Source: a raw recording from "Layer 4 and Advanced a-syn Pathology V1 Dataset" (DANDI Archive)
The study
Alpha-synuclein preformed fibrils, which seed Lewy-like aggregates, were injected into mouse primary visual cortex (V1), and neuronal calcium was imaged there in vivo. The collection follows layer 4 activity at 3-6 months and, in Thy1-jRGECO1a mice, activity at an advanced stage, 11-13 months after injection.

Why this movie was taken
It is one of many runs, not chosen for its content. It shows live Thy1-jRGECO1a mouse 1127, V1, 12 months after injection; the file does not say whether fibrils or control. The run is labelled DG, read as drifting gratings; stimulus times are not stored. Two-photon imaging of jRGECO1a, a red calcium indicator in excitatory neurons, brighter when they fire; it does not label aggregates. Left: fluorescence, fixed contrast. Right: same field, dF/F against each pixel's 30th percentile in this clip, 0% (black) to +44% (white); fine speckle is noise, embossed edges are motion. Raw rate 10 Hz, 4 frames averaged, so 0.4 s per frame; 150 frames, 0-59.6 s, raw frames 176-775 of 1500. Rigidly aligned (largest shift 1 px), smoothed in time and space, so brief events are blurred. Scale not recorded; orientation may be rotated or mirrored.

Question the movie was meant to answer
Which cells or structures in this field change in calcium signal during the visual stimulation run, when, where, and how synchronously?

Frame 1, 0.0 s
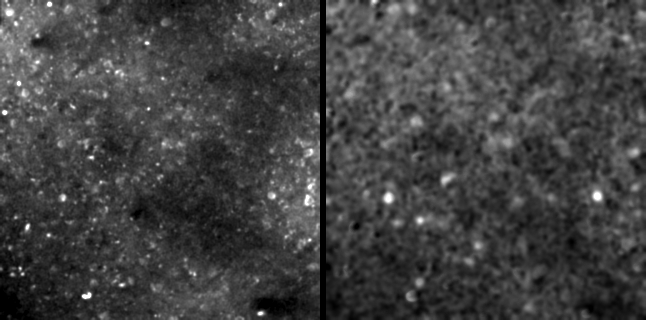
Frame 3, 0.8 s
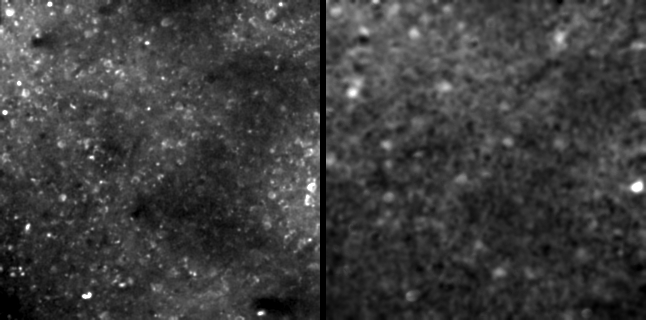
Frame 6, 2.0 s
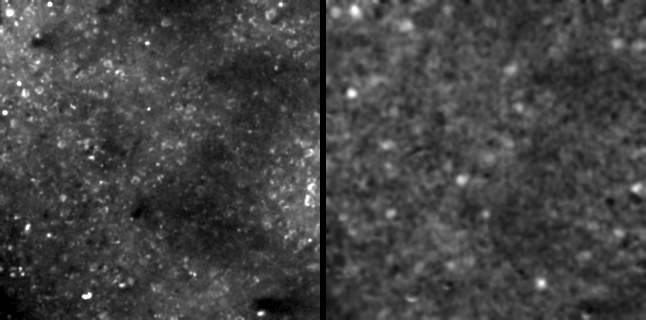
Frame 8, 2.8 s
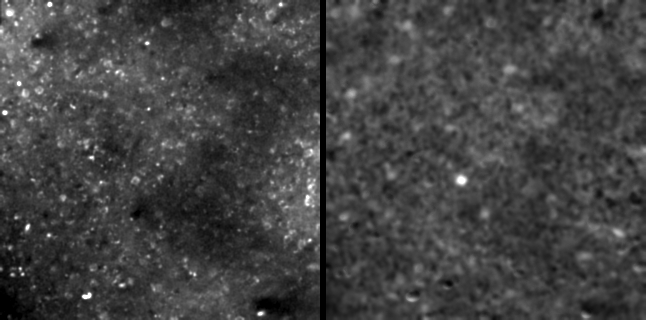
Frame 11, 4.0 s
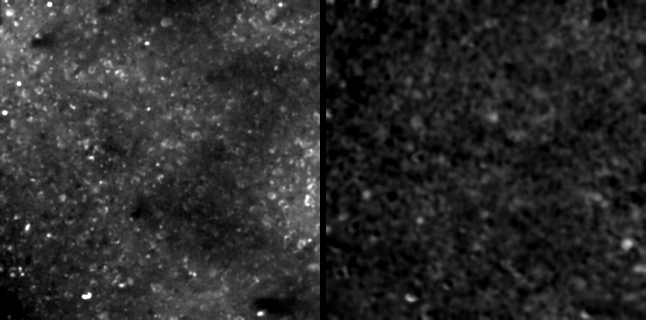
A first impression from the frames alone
A 32 s supercycle above the 4 s rhythm: active sets return eight cycles later. Seen: the side-margin neuron's four listed peaks (0.0, 11.6, 31.6, 43.6 s) form two pairs about 32 s apart. The soma that leads at 39.6 and 59.6 s is also bright at 27.2 s, and the beaded line beside it was active at 7.2-7.6 and 39.6 s. The 11.6 and 43.6 s frames share the side-margin neuron, the compact cell's neighbour and a touching mid-field cluster. The 23.6 and 55.2 s frames share that neighbour, the cluster and an elongated spot. The edge neuron leads at 0.8 s and returns near 33.6 s. Inference: eight stimulus conditions of 4 s each may repeat in a fixed order, so cells that skip cycles may do so because of stimulus identity rather than random failure. This would allow tuning to be partly recovered without stimulus times. Against it: the compact cell at 42.0 s and the upper-corner neuron at 21.6 s lack clear partners, and fewer than two supercycles are shown.

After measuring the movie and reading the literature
Grating responses repeat every eight 4-second cycles
In this one recording from mouse visual cortex, the set of active neurons returns after 32 seconds, as expected if eight visual patterns were shown in a fixed repeating order and some neurons prefer one or two of them.

Two tests that would settle the cause could not be run: comparison with the stimulus script, and extension to all 1500 raw frames. Two of the four other grating runs also failed to show the effect.

What is seen in this run is firm. Whole-field fluorescence pulses every 4 s. After removing local background, motion, drift and the response common to all cycles, the active set returns after eight cycles: all 7 of 7 testable pairs are positive and are 7 of the 8 most similar of 105. No shuffle of 20,000 matches the contrast with adjacent lags; allowing any lag from 2 to 10 gives p=.0003. The effect is present in every half of the field, without the cells tested by name and without the 100 brightest spots. It is carried by a minority: 51 of 250 spots repeat individually, against 12.5 by chance. The upper soma is the clearest, with peaks at 7.6 and 27.2 s returning at 39.2 and 59.6 s; the top-right neuron does not repeat.

Processing did not create it. Cubic detrending of a 60 s clip lifts middle lags even in spontaneous data, but the lag-8 contrast survives without detrending and when cycles are shuffled before detrending. Frame averaging blurs by about a second.

A second regularity points to a stimulus sequence. Cycles differing by 3 or 5, modulo 8, are next most similar, and those differing by 4 are among the least. Of 2,520 circular arrangements, the smoothest is a constant step of three. An interleaved series of eight orientations would do this; eight directions would be expected to make lag 4 similar (established knowledge). Which feature varied is inference, and held-out single-cell responses to ring neighbours are near zero.

Across movies the support is uneven. Mouse 1229 shows a weaker 32 s return (p=.003) and step three ranks first or second. The other run of mouse 1127 is marginal without the ring. Mouse 1165 shows no 32 s return, with low sensitivity from motion. Mouse 1232 shows none, although planted signals at half the main strength were detectable there. The spontaneous run of mouse 1127 lacks it, but it is one minute from one mouse.

The nearest paper opened, PMC6181368, already reports tuned responses to eight grating directions in this mouse line. The record gives no order and no paper was found. So the biology is ordinary stimulus selectivity in a 12-month animal of unknown treatment; nothing concerns synuclein. What remains is a probable fixed eight-condition order, recovered without labels in one run and supported in a second.

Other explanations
1. Chance pairing: 0 of 20,000 shuffles; p=.0003 after allowing any of lags 2-10. Very unlikely here.
2. Processing artefact. Cubic detrending lifts middle lags even in spontaneous data (raw lag-8 shuffle p=.003). But the contrast remains with no detrending (.164), constant or linear detrending, and four cycle starts (.150-.185). Shuffling cycles before detrending gives a null maximum of .133 against .181. Averaging 4 frames and 1-2-1 smoothing spread signals by about a second, not 32 s. Below 2%.
3. Motion, bleaching or light leak: shift at most 1 px, no bad frames, motion regression strengthens the result to .289, single somata repeat. Below 2%.
4. Intrinsic slow ensemble cycle or unrelated repeated behaviour: not excluded without a stimulus log; would have to match eight 4 s cycles and the step-3 order. About 8%. One spontaneous minute is a thin control.
5. Eight motion directions: fits step 3, but predicts that lag 4 (same orientation, opposite motion) is similar; it is among the least similar (-.139). About 20% for stimulus identity.
6. Another graded eight-level feature: about 20%.
7. Randomised blocks: contradicted within this run; across runs unresolved.

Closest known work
Nearest: PMC6181368 (opened, passages). Thy1-jRGECO1a mice, V1 two-photon imaging, eight grating directions, tuned and repeatable responses with known stimulus times. Same indicator and response type; different: anesthetized mice, known labels, no recovery of order. What is left as new is only the inferred 32 s fixed order in this archived run.
PMC6448874 (opened, passages): V1, eight directions at 45 degrees, random order per repetition, 10 Hz. Same tuning and repeatability; order random, not fixed.
PMC10849505 (opened, passages): V1 activity decoded during trained ordered sequences with known labels; passages read do not infer an unknown script.
PMC8643497 (opened, keyword passages): cortical activity after intrastriatal fibril seeding; hits showed no grating or sequence analysis.
PMC10684504, PMC11499870 (search openings only): familiar gratings; drift of preferred orientation.

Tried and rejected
All-pixel frame lag correlation: excess visible but mixed with dips made by subtracting the mean cycle. Raw lag-8 shuffle p values: significant even in the spontaneous run because of detrending, so replaced by contrast with lags 7 and 9. Simple order (step 1): rank 2427 of 2,520. Matching the fields of the mouse 1127 runs: only weak cross-correlation peaks (.05-.06), so no cell-by-cell comparison. Common phase of the 4 s rhythm across DG runs (4.8, 9.4, 37.1, 12.8, 4.3 raw frames modulo 40): too few runs to prove locked starts. Per-spot test in other runs: lag 8 count not distinctive in the other 1127 run (19 at lag 8 against 26 at lag 7), nor the spontaneous run (19 against 18), and only modest in 1229 (25 against 20). Low negative results in 1165 may be low sensitivity; in 1232 a main-sized effect is excluded.

